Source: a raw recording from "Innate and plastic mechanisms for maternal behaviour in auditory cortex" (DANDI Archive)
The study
Virgin female mice can learn to retrieve isolated, calling pups while co-housed with a mother and litter. The authors imaged calcium in excitatory or inhibitory neurons of female auditory cortex while playing pure tones, recorded pup calls, and calls morphed in tempo.

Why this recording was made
It is one of many, from naive and experienced females, collected to measure how cortical cells respond to sounds. This C57BL/6 virgin female had been co-housed with a mother and litter. Her right auditory cortex was imaged in vivo by two-photon microscopy; pure tones in half-octave steps were played, but tone times are not stored. The single grey panel shows a calcium indicator (type not recorded) in excitatory neurons; a cell brightens as calcium rises with firing. The clip is an excerpt, raw frames 737-970 of 1440, about 0.26 s apart, lasting 58.62 s. A centred 5-frame running mean (1.3 s) and 1.1 px smoothing blur fast events; fine flickering grain is photon noise. Contrast is fixed; motion and bleaching are uncorrected. Scale is not recorded, and the picture may be rotated or mirrored. Nobody chose the clip for its content; it may be uneventful.

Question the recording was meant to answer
Which excitatory cells change in brightness while tones are played, when, and how strongly? Without tone times, no change can be assigned to a particular tone.

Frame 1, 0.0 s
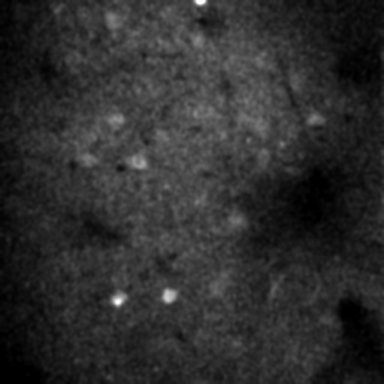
Excitatory neurons of this virgin female's auditory cortex sit in a dense mesh of dendrites and axons, the neuropil, where inputs relayed from the ear through the thalamus meet signals from other cortical cells. When such a neuron fires, voltage-gated channels admit calcium, which the indicator reports as a brightening that outlasts the spikes. In other work on auditory cortex, neighbouring cells often prefer different frequencies and respond unreliably, so tones should recruit scattered, sparse subsets. Co-housing with a mother and pups may alter that tuning, but one animal cannot show it.

At this moment most neurons are probably near resting calcium: only about ten cell bodies rise above the diffuse neuropil glow. One, beside a small dark spot that is probably a vessel in cross-section, forms a bright ring around a dimmer centre, as expected when indicator fills the cytoplasm and is largely kept out of the nucleus. Two compact cells lower down, and another cut by the upper edge, are far brighter and look filled. They may be firing, or may hold high resting calcium or excess indicator; one frame cannot separate these. The broad dark areas are probably shadows of blood vessels, which absorb light and could hide cells.

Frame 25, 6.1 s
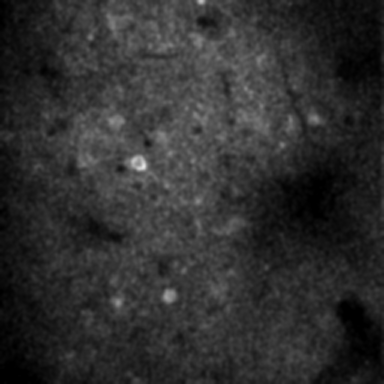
Activity passes between scattered single neurons rather than sweeping the field. The left of the two compact lower cells was caught after a burst of firing: its brightness falls mostly within two seconds, as calcium is pumped out or sequestered and unbinds from the indicator. Its neighbour fades only modestly, so a high resting signal is likelier there. A central spot smaller than a soma brightens by 1 s, peaks near 2 s and fades by about 5 s, a transient probably in a dendrite cut crosswise. The cell body near the thin vessel at right also peaks around 2 s, and a ring-shaped cell shows briefly near 3 s.

The ring cell beside the small vessel dims, then brightens abruptly by 6.1 s, suggesting fresh spiking. Vessels and small dark holes sharpen at the same time and other cells change outline, so a slight focal shift may contribute. Such sparse, staggered responses could be tone-driven or spontaneous.

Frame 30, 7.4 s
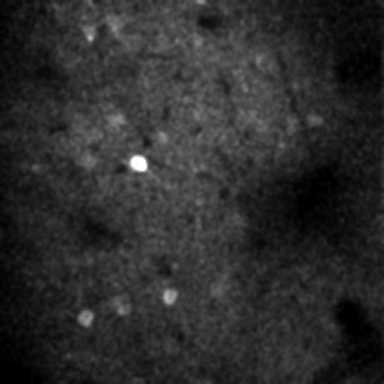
The neuron beside the small vessel goes into a strong calcium rise, probably from a sustained burst of spikes. Its ring brightens at each step until the whole soma saturates by 6.9 s, and it stays there. The centre vanishes because cytoplasmic signal from around the nucleus swamps it at this contrast, so calcium indicator need not have entered the nucleus. A thin neurite leaving the soma brightens too, probably as spikes spread into it and open its calcium channels. By 7.4 s the neurite is fading while the soma stays clipped; thin processes clear calcium faster, but clipping would hide a fall in the soma.

Three other cells rise nearly together with it: a ring-shaped neuron at lower left, barely visible at 6.1 s, a small wedge-shaped one near the upper left, and a soma pressed against the left compact cell, which makes that cell appear to change outline. The diffuse neuropil also swells by about 7% around 6.4 s and falls back by 7.4 s. Shared excitatory input could do this. A change of depth could too, since the dark shadows gain a similar fraction, but it hardly explains the saturating soma.

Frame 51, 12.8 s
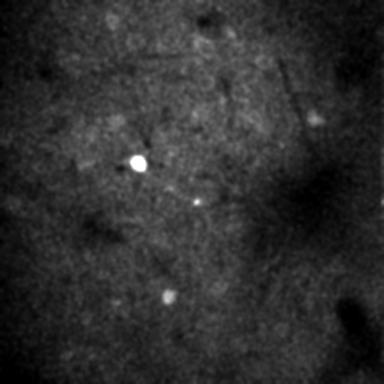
The neuron beside the small vessel fires in a second bout rather than holding one plateau. Its soma declines until a dimmer centre reappears at 10.2 s, then saturates again by 11.8 s. Its neurite reappears with this rise, supporting calcium entry driven by spikes spreading along it. By 12.8 s the near segment has faded, while a small spot farther out glows at the end of a faint, beaded trail in line with it. This is the central spot that flashed near 2 s, when this soma was dimming, so it more probably belongs to another cell's process than to a distal stretch of the same neurite; a spike would also travel far faster than this delay.

Other cells take turns. The lower-left ring cell and the upper-left wedge fade over about three seconds, as expected of calcium clearance. The neuron by the thin vessel brightens by 9.2 s and is dimmer by 12.8 s, while a small spot near the top peaks around 11.8 s. The right of the two compact cells peaks near 9.2 s, so its brightness is not just resting signal, as I suggested. Vessel sharpness still varies, so focus may affect the weaker changes.

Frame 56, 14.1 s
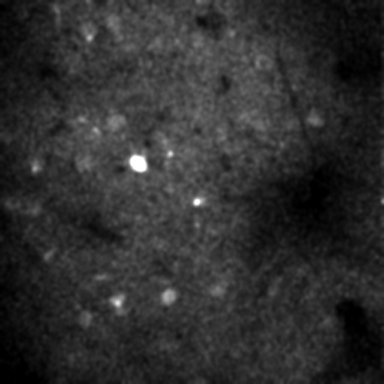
Several scattered cells and processes become active almost together, a larger group than the one that rose around 6-7 s. The left of the two compact lower cells begins to brighten again by 13.1 s and levels off around 13.8 s. Over the same second the upper-left wedge, the lower-left ring cell, a far-left cell, short neurite-like segments and a spot near the saturated neuron also brighten, followed by two small spots at upper left by 14.1 s. The wedge and the ring rose together before, which favours a recurring shared excitatory input, from a tone or a spontaneous burst of cortical activity. The diffuse neuropil swells by about 5% at the same time, peaking in all parts of the field near 13.4 s without travelling; the time averaging would stretch even a sudden common onset over about a second.

Focus is the main rival explanation: the right compact cell becomes more ring-like and some vessels change sharpness, so a tilt could bring the fainter structures into view. The distal spot brightens while its beaded trail fades, further weakening its link to the saturated neuron, whose own changes are hidden by saturation.

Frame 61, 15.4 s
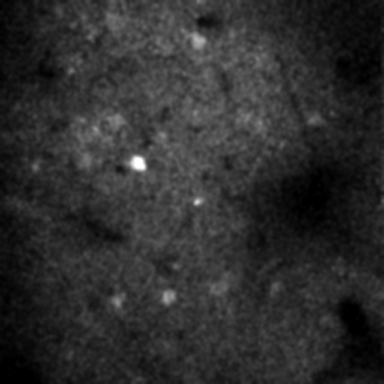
The group that became active together is falling silent, and its calcium is being cleared. The far-left cell, the left compact lower cell and the upper-left spots dim over about a second, and the lower-left ring is almost lost in the neuropil. The spot near the saturated neuron is nearly gone by 14.8 s, sooner than the compact soma fades, as expected of a thin process with much membrane for its volume. The shared decline fits a brief common input that has ended. The saturated soma's clipped area shrinks by about two-thirds between 13.8 and 15.4 s, so its calcium is now clearly falling from the top of its bout, though its core is still above the display limit.

One neuron goes the other way: a soma just below the dark vessel at the top emerges at 14.8 s and brightens through 15.4 s, probably from new spiking. However, the vessel near it changes outline and the hole beside the saturated neuron darkens, so a focal shift could contribute both to this appearance and to the widespread fading.

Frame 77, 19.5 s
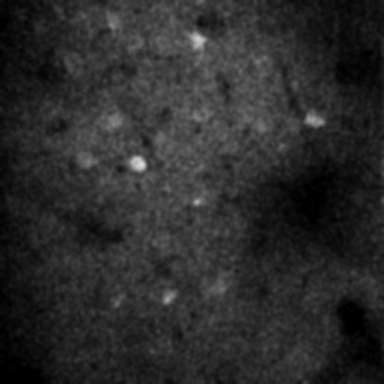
The neuron beside the small vessel fires once more and then quiets. Its saturated area almost disappears by 15.9-16.4 s, fills out again by 17.4 s, then shrinks until the whole soma falls below the display limit by about 18.9 s. A smaller third bout of spikes fits, followed by calcium clearance outpacing entry. The distal spot also rises again, peaking near 17.7 s, but its flash near 2 s without this soma still argues against a direct link. A short, tapered structure across a dark hole peaks around 16.1–16.6 s and fades while that soma is refilling, so the two are not locked together. Small spots at upper left and beside the broad shadow flash near 17.4 s, probably in thin processes, and the left compact cell fades after about that time.

Activity then moves to other cells. The neuron by the thin vessel rises from 18.7 s and is bright by 19.5 s, as the soma below the top vessel, which had peaked near 16 s and dimmed, brightens again. Shared input could recruit both, but the thin vessel and the right compact cell change outline at 19.5 s, so a focal shift may contribute.

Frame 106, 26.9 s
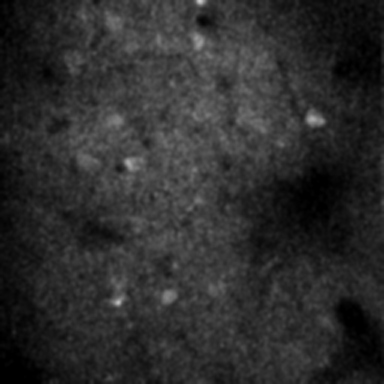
A small group in the lower field becomes active together while the neuron beside the small vessel quiets. By 22.0 s a compact spot above the lower cells is dazzling where nothing stood out at 20.7 s, and it then fades steadily until almost lost at 26.9 s. This fast rise and slow, one-way decay fit a burst of calcium entry followed by clearance, probably in a dendrite cut crosswise. The left compact cell and a forked process below also brighten at 22.0 s and soon fade, as the neuron by the thin vessel climbs to a peak near 22.3 s, so shared input is possible; the right compact cell peaks later, near 23.8 s, and the left one brightens again by 26.9 s.

The neuron beside the small vessel clears calcium until its dim centre returns at 22.0 s, and it goes on fading. What brightens at 23.0 s and again near 25.9 s is a crescent wedged between that soma and the vessel, probably the visible edge of a second neuron: the ring stays in place beside it and dims while the crescent shines. Sideways motion is far too small to explain this. The upper-edge cell rises within about a second from 24.4 s and stays bright, so calcium is likelier than tissue motion.

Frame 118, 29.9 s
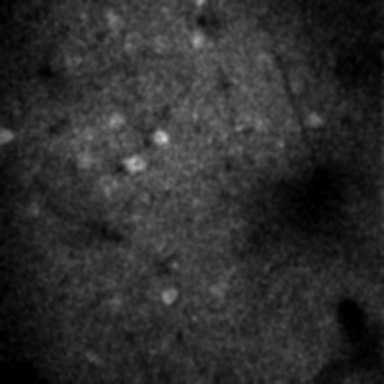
Activity hands over from one set of neurons to another. The crescent against the small vessel, probably the second neuron, and the soma below the top vessel brighten together, peak around 27.9–28.4 s and decline by 29.4 s, while a dot much smaller than a soma appears at 27.9 s and is gone by 29.4 s. Shared input could drive all three; the dot is probably a dendrite or axon cut crosswise. The ring cell beside the crescent stays near its lowest level throughout. Meanwhile the left compact cell and the neuron by the thin vessel lose signal, consistent with calcium clearance after firing stops.

As this group fades, a neuron just across a dark hole from the ring cell, where the short tapered structure stood near 16 s, emerges from the neuropil at 28.9 s and brightens through 29.9 s. A cell at the far-left edge joins from 29.4 s, and the ring cell itself begins to rise as the crescent dies away, so a full ring replaces the crescent by 29.9 s. New spiking in all three is likely, perhaps from shared input. The thin vessel sharpens at the same time, so a focal shift may contribute, especially for the edge cell.

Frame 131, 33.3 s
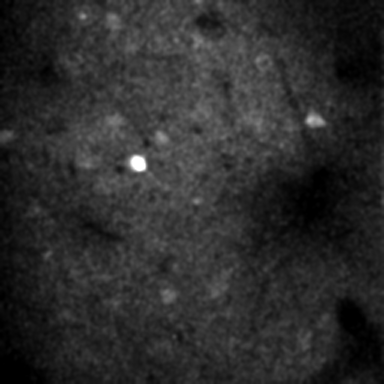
The neuron beside the small vessel fires another strong burst, its largest calcium rise since about 17 s. It climbs in two steps: the ring grows to 30.7 s, pauses, then brightens again by 31.7 s and saturates by 32.3 s. The crescent beside it stays dim, so this burst belongs to the ring cell alone. Its neurite lights up with the second step, then fades by 33.3 s while the soma stays clipped. This repeats the sequence seen around 7 s, so chance tilting is a less likely cause, though clipping still hides any fall in the soma. The distal spot rises only weakly from 32.3 s, which does not restore the link.

Its neighbour across the dark hole and the far-left cell peak around 30–30.5 s, during the first step, and lose signal through the second. A common input could have started all three, but the saturating burst does not recruit the other two. A small structure near the large lower vessel flashes at 31.7 s and fades within about a second. The neuron by the thin vessel brightens abruptly at 33.3 s, probably from new spikes. A faint ring cell beside that vessel's upper end sharpens from 32.8 s, as the top vessel broadens, so focus may explain it.

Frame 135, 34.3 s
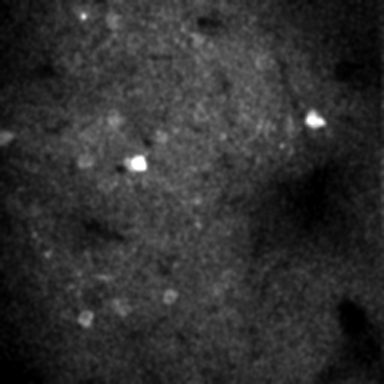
The neuron by the thin vessel goes on firing: its signal climbs at every step until much of the soma is clipped by 34.3 s, so calcium is still entering faster than it is cleared. The neuron beside the small vessel stays clipped, while its neurite is lost in the neuropil by about 33.8 s. The two somata are now bright together, but they began rising more than a second apart, so a single shared trigger is unlikely.

Another group comes on around 33.5–34.3 s. The lower-left ring cell reappears, faint at 34.0 s and distinct by 34.3 s, and the dimmer soma pressed against the left compact cell's place emerges alongside, as these two did near 6–7 s. A small, very bright spot at the upper left peaks at about the same time, and the far-left edge cell and the crescent beside the small vessel brighten again; the saturated soma's new shoulder is that crescent, probably its neighbour firing. The diffuse neuropil also rises by about 6%, so common input could explain the group. Focus is a rival, because over the same second the right compact cell gains a dim centre and the faint ring beside the thin vessel's upper end dissolves.

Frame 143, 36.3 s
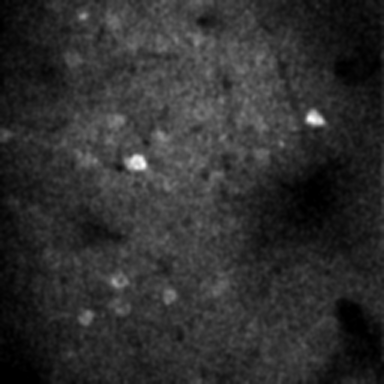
The neuron beside the small vessel is winding down from its burst: its clipped area shrinks and the soma's dim centre returns by about 36.1 s, as clearance overtakes calcium entry. The crescent on its vessel side peaks near 35.1 s and then dims as well. A faint beaded process appears around 34.8–35.3 s beyond the end of the neurite, pointing toward the distal spot, which is only weakly lit. The brighter bead at that moment is a different one, more than a soma's width farther on, which also shone with the groups near 6.7 and 13.6 s and fades after 35.3 s. The trail could be a branch of this neurite or another cell's process; it lights too late for spike conduction alone.

The neuron by the thin vessel stays clipped until about 35.6 s, then its bright area contracts slightly. Small beads next to it flash around 35.1–35.3 s, probably in a thin process. The lower-left ring cell brightens until about 35.3 s and then fades, while a neuron just above this lower group emerges and grows into a bright ring around a dark nucleus by 36.3 s. Fresh spiking is likely, but an upper-left cell also surfaces at 35.6 s, so a focal shift could contribute.

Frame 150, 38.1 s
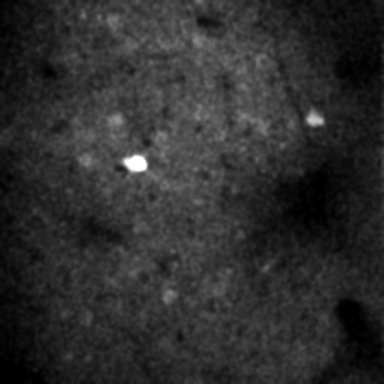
Two neighbours now fire together: the neuron beside the small vessel starts a fresh burst just as its last one was being cleared, and the crescent between it and the vessel, probably a second neuron, rises to one of its strongest peaks. The ring cell dips until about 36 s, with its centre still visible, then is largely clipped by 37.4 s and fully so by 38.1 s. The crescent starts from a low point near 37 s and nearly triples by 38.1 s, which stretches the clipped patch toward the vessel. A faint stretch of the ring cell's neurite appears by 37.9–38.1 s, weaker than in the burst around 32 s, while the distal spot does not clearly return.

Other neurons do not join them. The neuron by the thin vessel dims steadily, as expected when spiking stops and calcium is pumped out. The bright ring cell above the lower group fades within about a second, as do the lower-left ring and the soma between them; only the compact cell to their right persists. Clearance fits, but the thin vessel sharpens and a dark spot appears at upper left by 37.4 s, so a focal shift may hasten these losses and reveal the short process that appears at lower right by 38.1 s.

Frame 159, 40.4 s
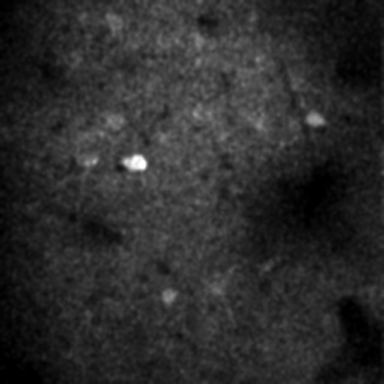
The neuron beside the small vessel finishes its burst and begins clearing calcium, after the crescent next to it. The crescent peaks near 38.4–38.9 s and then declines, so the vessel side of the joint bright patch drops out first, whereas the ring cell stays clipped to about 40 s and falls after 40.4 s. The ring cell's neurite is traceable to 39.4 s and almost gone by 39.9 s. It again fades before its soma, as around 7 and 32 s; faster clearance in a thin process fits, but the clipped soma could already be falling unseen.

On the far side of the small vessel, a small spot at the edge of a dim soma brightens abruptly between 39.9 and 40.4 s, and fine processes appear beside it. The soma as a whole hardly changes, so the calcium rise is probably local to a dendrite or axon crossing there, though a tilt could also bring such processes into view. The neuron by the thin vessel continues its slow decline. Small spots flash at lower left around 38.9–39.4 s, and the short process at lower right brightens to a peak near 39 s and fades, while the persistent compact cell stays low. Thin-vessel sharpness varies, so focus may contribute.

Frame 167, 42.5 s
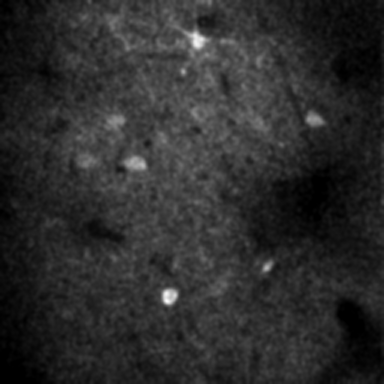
A new group becomes active as the neuron beside the small vessel quiets. The soma below the top vessel and the persistent compact lower cell both begin to brighten around 41.7 s and are partly clipped by 42.5 s. A small spot beneath that soma and the short process at lower right, which had lit alone near 39 s, brighten by 42.2 s. Several neurites radiating from the top soma light up with it, probably as spikes spread into its dendrites and admit calcium. Such a close onset suggests shared input, from a tone or spontaneous activity; the averaging could stretch a sudden start to this length. Vessels sharpen and a dark vessel segment appears nearby, so focus may reveal some neurites, but it hardly explains such large rises in separate cells.

The neuron beside the small vessel falls below the display limit as calcium is cleared. Across that vessel, the spot at the edge of the dim soma peaks near 41.2 s and vanishes by about 42.5 s, leaving the soma as it was. This supports a local signal in a process crossing the cell rather than somatic spiking.

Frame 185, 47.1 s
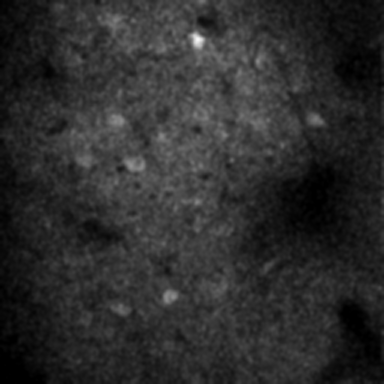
The group that became active together now separates: the soma below the top vessel keeps firing after the compact lower cell has stopped. The compact cell is brightest until about 43.3 s and then dims steadily, and the short process at lower right is mostly gone by 44.8 s, as expected of calcium clearance. The top soma's clipped area grows until about 44.0 s and is shrinking by 47.1 s. One of its neurites is brightest at 44.0 s and has lost two-thirds of its signal by 45.1 s, while the soma stays clipped, so the thin-process-first order is not peculiar to the neuron beside the small vessel, though clipping again hides the start of the soma's fall. A shared input could have started both cells, with each one's own spiking setting how long it lasted.

Several small spots and a short process around the compact cell flash near 44.0 s and fade by 45.6 s, probably thin neurites. The neuron beside the small vessel relaxes to a dim ring. A soma left of the compact cell emerges at 47.1 s; it is the one that brightened with the lower-left ring near 7 and 35 s, not the left compact cell, which has stayed dark since about 30 s. Focus could contribute.

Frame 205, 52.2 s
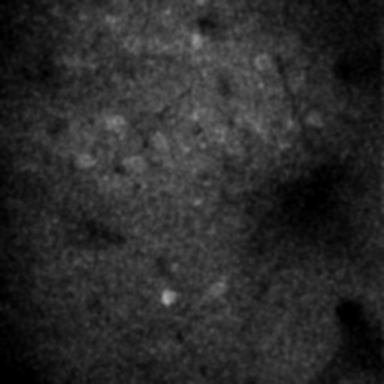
Most of the field falls quiet, with one clear exception: the compact lower cell fires again on its own. It holds a modest signal to 48.9 s, jumps close to the display limit by 49.7 s, stays bright at 50.4 s and then dims, as a short burst followed by calcium clearance would. The soma to its left had peaked near 47.6–47.9 s and was nearly lost by 49.7 s, and the soma below the top vessel was still clearing calcium from its long bout. The compact cell and the top soma therefore no longer share an onset, so whatever recruited them together near 42 s does not bind them. The short process at lower right, active with both then, stays dark.

Beads beside the thin vessel flash at 50.4–51.5 s and are mostly gone by 52.2 s, while the adjacent soma does not rise, so they probably belong to another cell's axon or dendrite. The neuron beside the small vessel fades towards rest. By 52.2 s the ring cell at the thin vessel's upper end returns and a fine dark vessel surfaces centrally, suggesting a focal shift rather than new firing.

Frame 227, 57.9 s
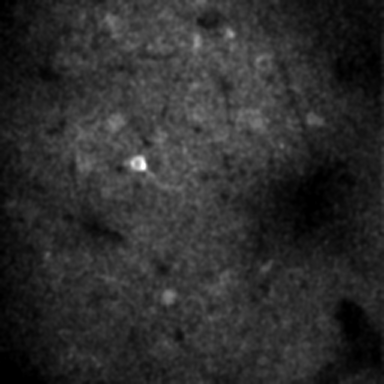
The neuron beside the small vessel fires again after lying near rest since about 47 s. Its soma is barely above the neuropil at 56.8 s, yet by 57.9 s its ring is largely clipped around a still-visible centre. A neurite lights up with it and curves away unusually far, probably as spikes spread along it and admit calcium. That course bends away from the distal spot, which does not join in, so the two are probably not one process.

Before this burst, two lower-left cells take turns. The soma that was active near 48 s brightens again at 54.0 s and is fading by 55.0 s; a ring cell just above it emerges then, is clearest at 56.1 s and gone by 57.9 s. Both suggest brief spiking, though tilt could shape them. The persistent compact cell only clears calcium, while a small spot beside the top vessel, which had flashed near 11.5 s, brightens again from 56.8 s. The ring near the thin vessel's upper end fades and returns, so focus still varies, but it hardly explains the bursting soma.

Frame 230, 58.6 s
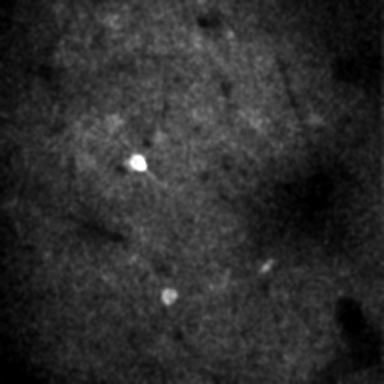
The neuron beside the small vessel keeps firing to the end of the excerpt, with calcium entering faster than it can be removed: the clipped part of its soma spreads inward from the ring until only a trace of the dimmer centre remains at 58.6 s. Its neurite's far, curving stretch fades from 58.1 s while the segment next to the soma stays lit. Faster clearance in the thin process would fit, but so would that stretch tilting out of focus.

The persistent compact lower cell, which had only been clearing calcium, now brightens, mostly between 58.4 and 58.6 s, probably from new spikes. The short process at lower right rises alongside it, from 58.1 s. These two also brightened together near 42 s, but the process lit without the cell near 39 s and stayed dark during the cell's burst near 50 s, so any shared input reaches them only sometimes. This time the soma below the top vessel does not join.

The ring near the thin vessel's upper end vanishes as that vessel sharpens, so focus is still shifting and may contribute to these smaller rises.

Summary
Auditory-cortical excitatory neurons receive sound-related and local inputs. When they spike, calcium enters through voltage-gated channels, brightening the indicator until pumps and stores clear it. Here strong activity stayed sparse and shifted between scattered cells; no travelling wave appeared, though the diffuse neuropil swelled by 5–7% around 6.4, 13.4 and 34.5 s. The neuron beside the small vessel was most active: it rose strongly from 6.1 s, remained high with fluctuations until about 18 s, then was active again around 30–36, 37–41 and 57–58.6 s, relaxing towards rest between about 47 and 57 s. A crescent between it and the vessel, probably a second neuron, brightened separately near 23, 28, 35 and 38 s. The neuron by the thin vessel had a strong bout at 33.3–36 s and cleared slowly. Small groups brightened nearly together around 6–7, 13–14, 22, 34 and 42 s, consistent with shared input; onsets clustered beyond chance near 6 and 13.5 s only when faint spots were counted, which focus could also cause. After the 42 s onset, the top soma outlasted the compact lower cell, which brightened without it near 50 s. Brief spots were probably thin neurites. Sideways motion was small, but depth changes make weak appearances uncertain; they hardly explain repeated saturation of isolated somata.

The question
The movie answers this partly: it shows which cells changed and roughly when, but not which tones, if any, caused it. The clearest cells are the neuron beside the small vessel (dim ring at 0.0 s, clipped at 15.4, 33.3 and again largely at 58.6 s), its crescent-shaped neighbour (28.2 s), the neuron by the thin vessel (clipped at 34.3 s), and the soma below the top vessel with the compact lower cell (42.5 s). Strength can only be ranked roughly, because clipping hides peaks, averaging blurs onsets, and motion and bleaching are uncorrected. Without tone times, evoked and spontaneous activity cannot be separated, and one excerpt cannot show an effect of co-housing.

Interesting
1. The neuron beside the small vessel bursts repeatedly while most neighbours stay dim. It could be driven by several tones, intrinsically excitable, or overfilled with indicator. In mice trained on a sound, about 5% of layer 2/3 neurons answer it with prolonged bursts (PMC7459331), but nothing here shows this is such a cell. The recurrence is clear; its cause is not. Aligning all 1440 frames to a tone log, adding silent trials and recording its spikes would help.

2. Neurites lose signal before their somata, near 7, 33 and 39 s, and in the top soma by about 45 s. Faster clearance in thin processes probably contributes, but in other work somatic calcium decays only about 1.5 times more slowly than in the nearby dendrite (PMC6664352), so clipping of the much brighter somata, continued firing or tilt probably adds to the lag. Confidence is low to moderate. Faster volumetric imaging without clipping, with a calcium-insensitive marker, would test it.

3. The compact lower cell and the short process at lower right brighten together near 42 and 58 s, but the process also lit alone near 39 s and did not join the cell's burst near 50 s. It is therefore probably not simply that cell's own neurite; they may sometimes share input. Confidence is low. Shuffled correlations across the full recording and tracing in a structural stack would discriminate.

